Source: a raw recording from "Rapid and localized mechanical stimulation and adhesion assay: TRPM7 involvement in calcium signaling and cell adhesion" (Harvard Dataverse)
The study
The authors vibrate the soft gel beside single human umbilical vein endothelial cells (HUVECs) with a glass probe and image intracellular calcium. One series varies the gel coating; the other compares siRNA against TRPM7, an ion channel with a kinase domain, with non-targeting siRNA.

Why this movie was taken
It is one of many recordings in the siRNA series, not selected for what it shows. The cell received TRPM7 siRNA 2 days earlier (from the file name) and sits on fibronectin-coated 20 kPa polyacrylamide at 37 C. Left: DIC. Right: same field, YPet/ECFP ratio of the Cameleon calcium sensor (higher = more calcium; log scale, blue <=1.5, cyan 2.0, green 2.7, yellow 3.7, red >=5). Brightness follows sensor fluorescence; colour in dim areas is unreliable. 40x widefield, about 0.4 µm per pixel (inferred). 34 unevenly spaced frames over 740 s: 30 s apart to 120 s, a gap to 197 s, then about 6-9 s apart to 290 s, then 30 s. The stimulus (about 207 Hz, brief) falls in the gap between frames 5 and 6; the vibration is not filmed and the probe position is not logged. Fluorescence was smoothed and background-subtracted, without bleach or drift correction.

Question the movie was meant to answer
Does the calcium ratio differ before and after the vibration in this siRNA-treated cell, and if so where and for how long?

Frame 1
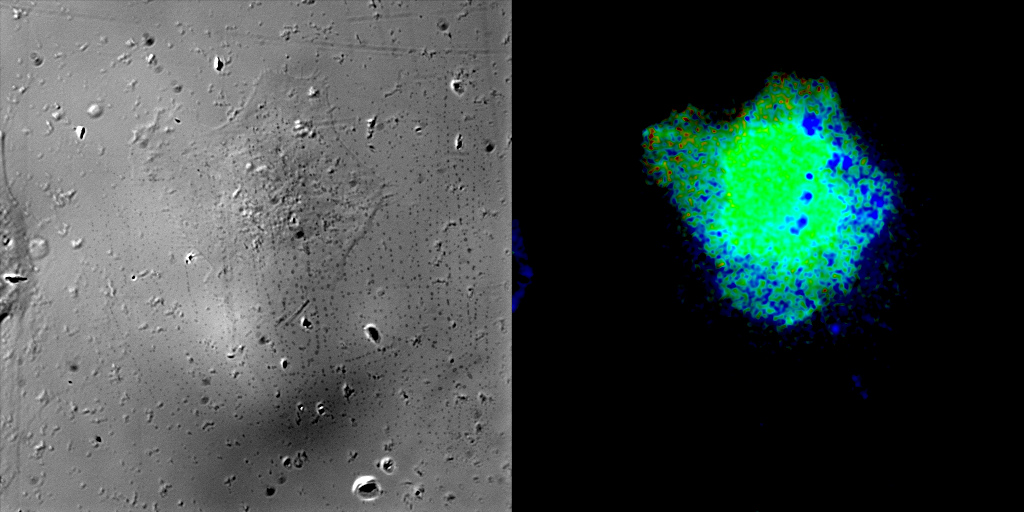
This endothelial cell is probably at rest, although one frame cannot establish a stable baseline. It is spread through integrins on fibronectin-coated gel, with a granular, organelle-rich centre in DIC grading into thin, broad lamellae. In endothelial cells generally, pumps keep cytosolic calcium near 100 nM by moving it out of the cell or into the ER; IP3 receptors release it from the ER, and plasma-membrane channels admit it from outside. One such channel is TRPM7, which passes calcium and magnesium and carries a kinase domain. The siRNA should have reduced TRPM7, but nothing here shows how far. Vibrating the gel should pull on the adhesions and cortex, testing whether force still raises calcium.

Cameleon reports calcium binding as increased FRET from ECFP to YPet. Its ratio is fairly even across the thick cell body, about 2.2 to 2.7, with no wave or local calcium source evident. The mottled highs and lows in the lamellae are best read as noise, since thin cytoplasm holds little sensor. A few discrete low-ratio spots in and beside the cell body are probably vesicles, perhaps autofluorescent or acidic enough to dim YPet, rather than calcium-poor cytosol. The neighbouring cell has too little signal to interpret.

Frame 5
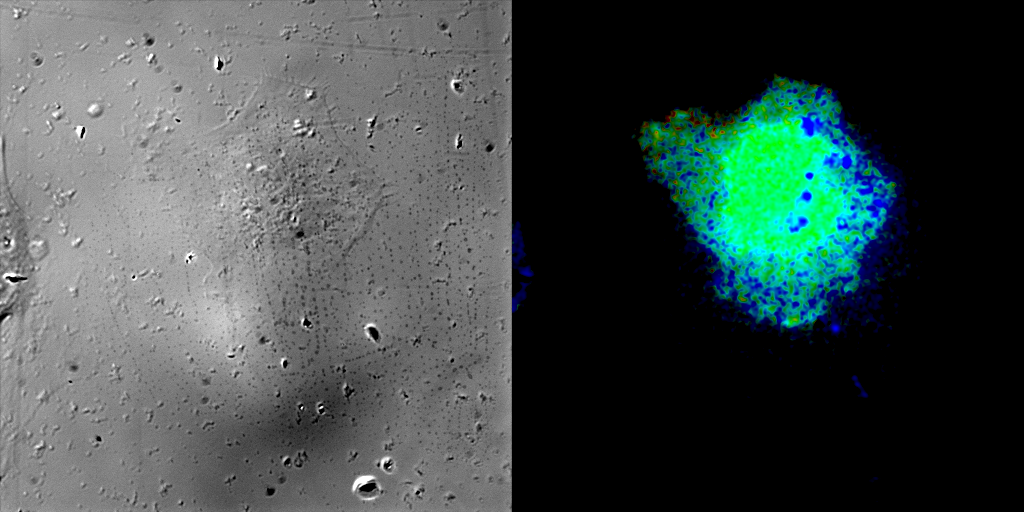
The endothelial cell is holding its resting calcium steady, with influx and leak presumably balanced by pumping, while its edges slowly turn over. By the acquisition schedule this baseline lasts 120 s. The Cameleon ratio in the thick cell body stays at about 2.3 to 2.5, drifting down by only about 3%, with no spike or wave. This supports the earlier guess of a resting cell, though sampling every 30 s could miss brief local release through IP3 receptors. A steady baseline does not show that TRPM7 was lost, since pumps and other channels could hold the same level.

The fine mottling in the lamellae reshuffles from frame to frame, as noise would, while the low-ratio spots keep their places, which fits vesicles. The pointed corner reads higher (about 2.4) than the rounded lamella and the flank (1.8-2.0). That is probably background subtraction error in thin cytoplasm, although a real gradient cannot be excluded.

In DIC the margin beside the pointed corner draws back by roughly 3 µm, with fine radial strands left outside it, probably retraction fibres still anchored to fibronectin. The pointed corner meanwhile pushes out by roughly 4-5 µm. Adhesions are therefore already being released and made without any stimulus.

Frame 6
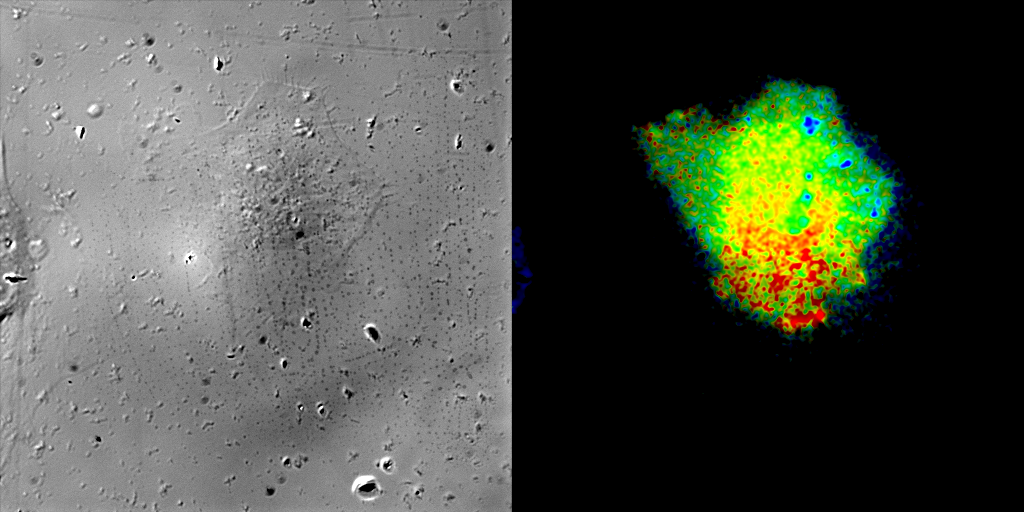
The endothelial cell has responded to the vibration: cytosolic calcium is now raised across the cell, most strongly in the broad rounded lamella at one end. By the acquisition schedule this first view after the stimulus is at 197 s, up to 77 s after the last resting frame.

The Cameleon ratio has doubled in the rounded lamella, from about 2.0 to 3.9, with its tip above 4.5 and patches at the top of the scale. In the thick cell body, where signal is reliable, it has climbed from 2.3-2.5 to about 3.9 next to that lamella but only 3.4 farther away. The pointed corner and the margin opposite the rounded lamella have risen by only 10-20%. Because the gradient is in the change from rest, a fixed offset cannot produce it. In untreated HUVECs such vibration raises calcium most near the probe and needs extracellular calcium, and spread across the cell needs PLC and ER stores (PMC3203865). The rounded lamella was therefore probably nearest the probe, although one frame cannot show where the signal began.

TRPM7 siRNA has not abolished the response. Residual TRPM7, other stretch-activated channels or IP3 receptors could supply the calcium. The rounded lamella keeps its hold on the gel, while the opposite margin has drawn back a little more over its retraction fibres, no faster than before the stimulus.

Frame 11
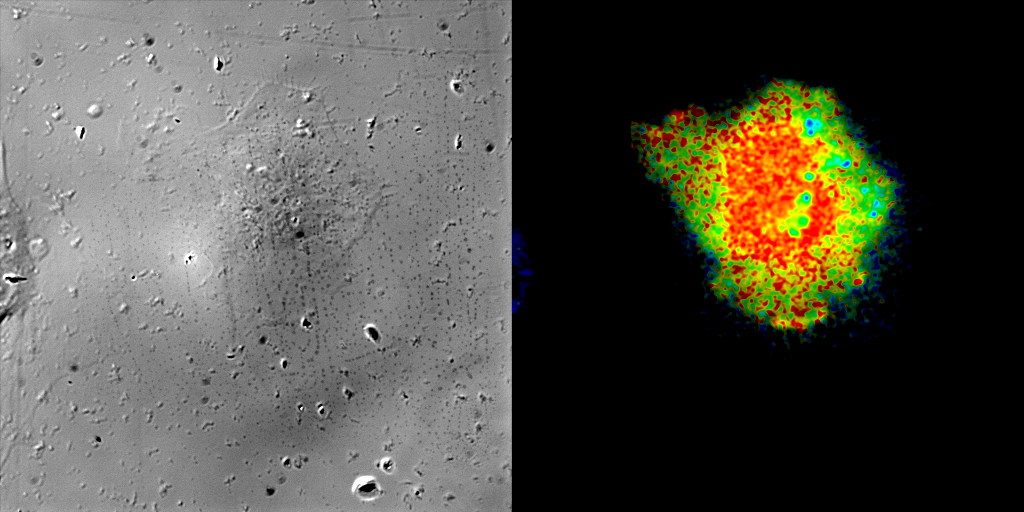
The endothelial cell's calcium signal has spread from the rounded lamella that first read highest through the rest of the cell. By the acquisition schedule this takes 32 s, ending at 229 s. The Cameleon ratio in the thick cell body climbs from 3.4-3.9 to about 4.4, most of it within the first 12 s, then more slowly. The rounded lamella's tip eases from about 4.6 to 3.8, while the pointed corner and the opposite margin catch up, from 2.6-2.8 to 3.6-3.7. The flank rises too, to about 3.0 from a lower resting value.

This order favours a signal starting near the rounded lamella, perhaps where strain was greatest, over a fixed regional offset. Entry there may have spread through calcium-triggered PLC and IP3-receptor release, as proposed for untreated HUVECs (PMC3203865), with diffusion evening it out; the ratio cannot separate entry from release. Input still slightly outpaces clearance in the body. YPet bleaching would lower the ratio, so it cannot explain this rise. The low-ratio spots stay put. The margin opposite the rounded lamella keeps creeping back without speeding up, so the high calcium brings no abrupt contraction.

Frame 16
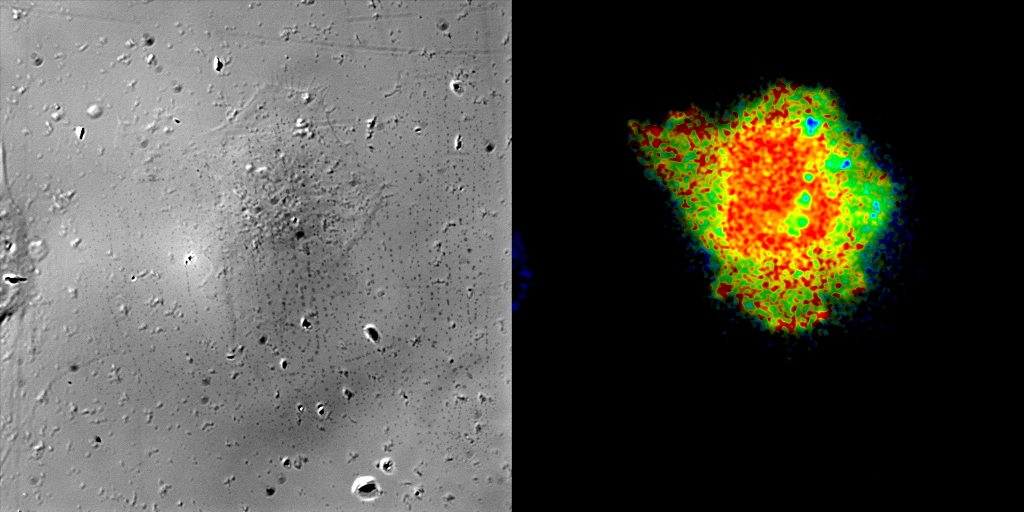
The endothelial cell has stopped building its calcium signal and is holding it high. On the acquisition schedule this interval lasts 37 s, from 229 to 266 s. The Cameleon ratio in the thick cell body stays at about 4.3-4.5, some 1.8-1.9 times its resting level, cresting near 252 s, with no further wave or spike. The body nearer the rounded lamella has slipped slightly by the end. Under a tenth of the body reads at the top of the scale, so display clipping hides little, although a nearly saturated sensor could still mask small changes.

The vibration was brief, so the elevation outlasts it. Calcium delivery and clearance are probably near balance, with PMCA and SERCA pumps working against continued supply. Release from the ER may have triggered store-operated entry, or residual TRPM7 and other channels may still admit calcium; the ratio cannot tell these apart. The flank still reads lower, near 3.0, but that is about 1.6 times its own resting 1.8, so most of the difference is a fixed thin-cytoplasm offset rather than a late-arriving signal. The margin opposite the rounded lamella goes on retracting slowly, and the cell otherwise stays spread.

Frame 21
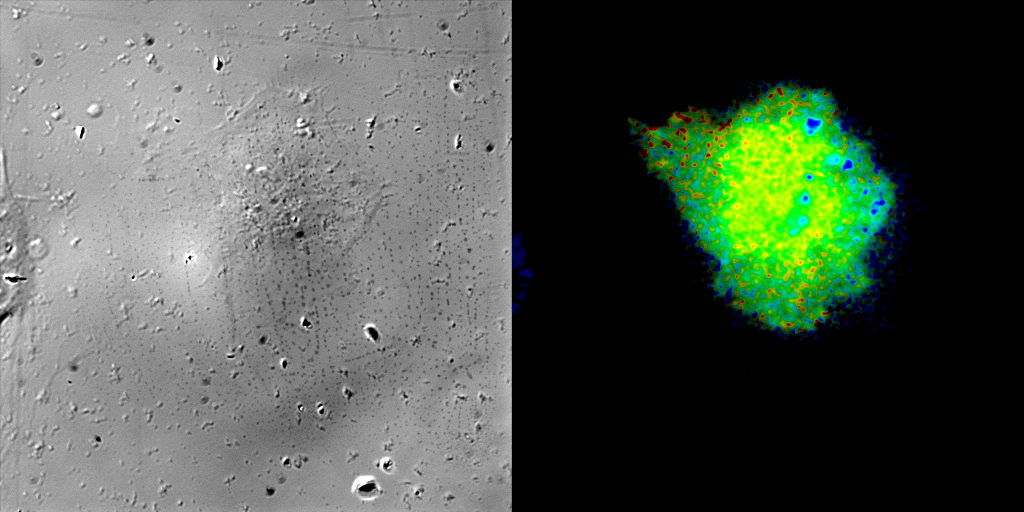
The endothelial cell is now clearing its calcium signal: removal has overtaken supply in every region within a few seconds. On the uneven schedule this interval runs from 266 to 350 s. The Cameleon ratio in the thick cell body falls from about 4.4 to 4.0-4.1 by 290 s, then to about 3.4 at 320 s and 3.1-3.3 at 350 s. Half the rise is gone by about 320 s. The fall then slows, and the cell has not yet returned to its resting 2.3-2.5.

The lamellae drop together with the body, with no clear retreating wave, which suggests cell-wide pumping by PMCA and SERCA as entry or ER release wanes. The rounded lamella's tip may turn down about ten seconds before the rest, but it is thin and noisy. YPet bleaching may contribute, since imaging was denser after the stimulus, but the steady baseline argues against it as the main cause. The margin opposite the rounded lamella continues to draw back at about 1 µm per minute and looks slightly more ridged, perhaps from mild ruffling. The pointed corner has stopped advancing.

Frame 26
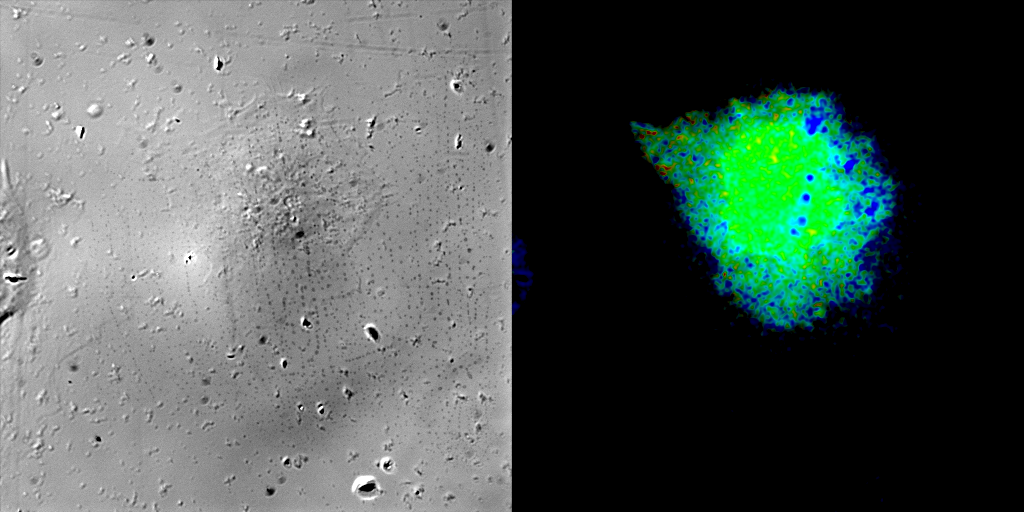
The endothelial cell has brought its calcium most of the way back to rest, and clearance is slowing as it gets there. On the uneven schedule this interval runs from 350 to 500 s. The Cameleon ratio in the thick cell body falls from about 3.1-3.3 to roughly 2.8 in the first 60 s, then eases to about 2.5-2.65, leaving less than a tenth of the peak rise. PMCA and SERCA pumps work more slowly as calcium falls, so this tapering fits supply having largely shut off. YPet bleaching could account for some of the late drift.

The lamellae fall too, with no second wave or spike. The low-ratio spots stand out more sharply as the cytosol around them falls, and a fainter companion spot, already present at rest but blurred into its neighbour at high calcium, becomes distinct again.

The cell's edge is being reorganised. The margin opposite the rounded lamella has drawn back another few micrometres. Between it and the pointed corner, the formerly concave edge begins to push outward as a small projection, while the pointed corner starts to narrow. This protrusion appears as calcium declines, but the timing alone does not show that calcium drives it.

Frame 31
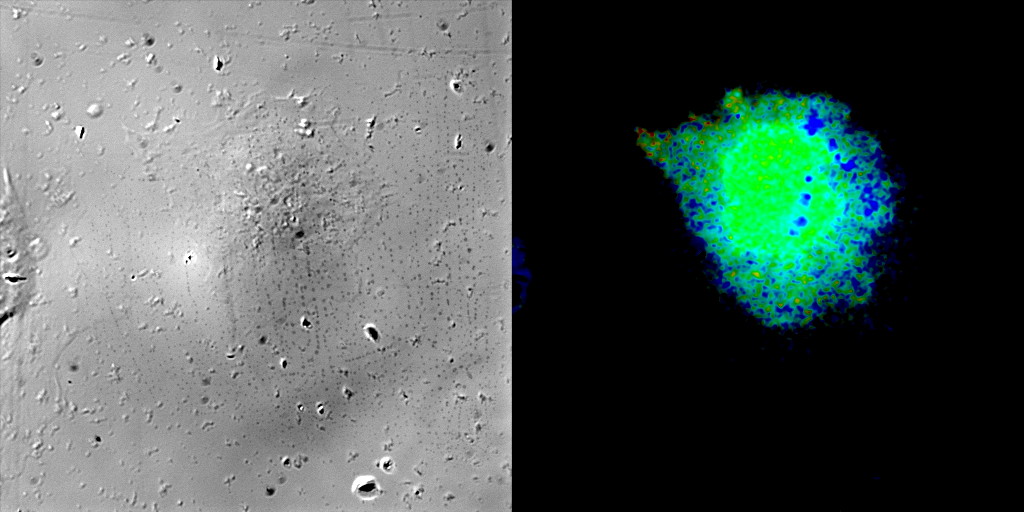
The endothelial cell has settled back to resting calcium and is holding it there, with pumping and leak probably in balance again. On the uneven schedule this interval runs from 500 to 650 s. The Cameleon ratio in the thick cell body eases only from about 2.5-2.65 to 2.4-2.5, within 2-4% of its pre-stimulus value. No second wave or oscillation appears, although 30 s sampling could miss a brief one. The vibration was therefore followed by one long transient: above half its peak for about two minutes of filmed time, and nearly gone about five minutes after the first view, rather than a lasting reset. YPet bleaching could explain the small residual decline.

The small projection beside the pointed corner grows outward by about 4 µm and persists, visible in DIC as well as by sensor signal, so it is a real local protrusion. Its slightly high ratio is unreliable in such thin cytoplasm. The pointed corner shortens and narrows, and the retracting margin next to the projection slows almost to a halt. The rounded lamella, which first read highest, shows no comparable change. The low-ratio spots remain, as vesicles would.

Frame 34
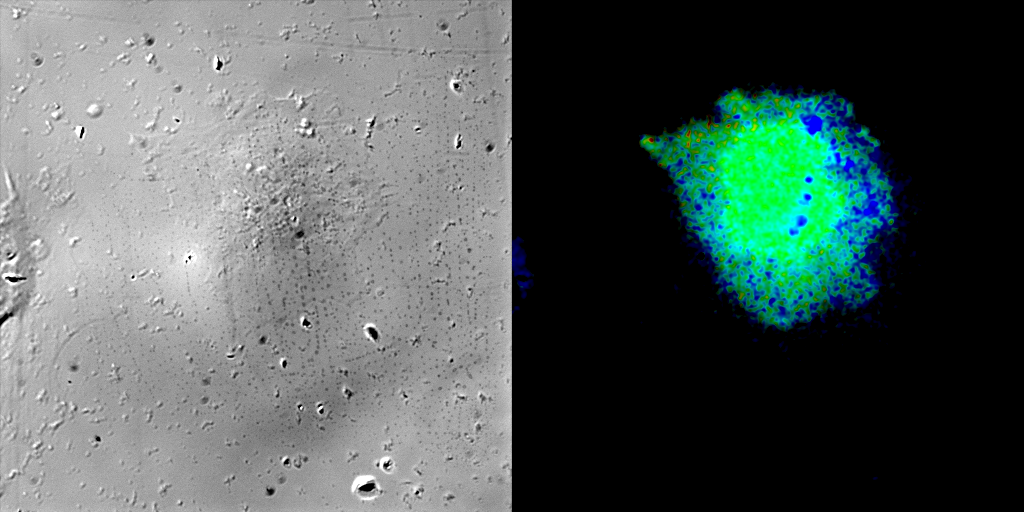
The endothelial cell is staying at rest: on the uneven schedule this last interval runs from 650 to 740 s, and the Cameleon ratio in the thick cell body holds at about 2.3-2.5 with no second wave or spike. That matches its pre-stimulus value to within about 3%, as expected if pumping again matches leak, and leaves little room for lasting YPet bleaching in the body.

The small projection stops advancing and broadens into a rounded lobe, while the pointed corner goes on narrowing, to about half its resting width near the tip. DIC shows the corner's edge moving inward too, although fading sensor signal may exaggerate it. This fits ordinary edge remodelling of the kind the cell was already doing before the vibration. The low-ratio spots persist beside resting cytosol, as vesicles would.

Overall, calcium nearly doubled across this cell after the vibration, reading highest first in the rounded lamella, and returned to near baseline about five minutes after the first view. TRPM7 siRNA therefore did not abolish the response, but without measured knockdown or a control cell here, TRPM7's contribution remains unknown.

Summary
This endothelial cell keeps resting cytosolic calcium low by balancing entry and leak against pumping. Cameleon reports a steady ratio of about 2.3-2.5 in the thick cell body through the first 120 s. In the first frame after the vibration (197 s by the schedule, labelled 112 s), calcium is already raised cell-wide, to 3.4-3.9 in the body, and has doubled in the broad rounded lamella at one end, while the far margin and pointed corner have risen only 10-20%. Over the next 32 s the far regions catch up and the body climbs to about 4.4, holding at 4.3-4.5 until about 266 s.

Clearance, probably by PMCA and SERCA, then overtakes supply. The body falls to 3.1-3.3 by 350 s, about 2.5-2.65 by 500 s and 2.3-2.5 by 740 s. Channel entry, ER release or both could have supplied the calcium; in untreated HUVECs both are needed for a cell-wide response (PMC3203865). The cell stays spread, but its edges remodel throughout, starting before the vibration.

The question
Yes: the ratio differs clearly before and after the vibration, rising 1.8-1.9-fold in the cell body. Compare the 0 s frame with those labelled 112 and 336 s. The rise reaches the whole cell, including the low-reading flank, and starts strongest in the rounded lamella, probably the part nearest the probe. Half the rise is gone by about 320 s, and more than nine tenths by 500 s, about five minutes after first view (labels 561 and 740 s).

The movie answers timing and location only partly. Up to 77 s around the stimulus is missing, so onset and true origin are unseen, and noisy lamellae and possible sensor saturation limit exact values. Without a sham it cannot establish causation. Five other recordings from the series do not settle TRPM7's role: two non-targeting cells rose 1.4-1.5-fold, less than this cell, while three other TRPM7-siRNA cells rose by about a quarter, barely, or not at all. Those three were filmed on another date after longer gaps, and knockdown is not measured in any recording.

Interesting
1. The rounded lamella overshoots: it reads highest at first view and eases within about 12 s while the body is still rising (labels 112 to 157 s). Its high surface-to-volume ratio may speed both entry and extrusion, or a wave may have passed through. The starting gradient is certain; the overshoot is fairly certain, and its mechanism is a guess. Test it by imaging through the stimulus with the probe position logged, in calcium-free medium or with IP3 receptors or PMCA inhibited.

2. The low-ratio spots rise and fall with the cytosol yet always stay below it. They are at least as bright as their surroundings, and some coincide with granules or ring-shaped vesicles in DIC, so they are not gaps lacking sensor. Autofluorescent or acidic vesicles overlain by responsive cytoplasm would do this; independent calcium stores are less likely. I am moderately confident. Test it with LysoTracker, confocal sections and sensor-free cells.

3. The margin opposite the rounded lamella retracts by about 10 µm in all, leaving retraction fibres, at a pace that does not quicken when calcium rises and that slows after about 500 s. The pointed corner advances before the stimulus and up to about 290 s, then withdraws and narrows, and a new lobe pushes out between the two from about 350-400 s. The movements are clear in DIC. The early retraction cannot have been caused by the vibration; whether the calcium signal influenced the later changes is open. Test it with a membrane marker, unstimulated cells and a myosin inhibitor.

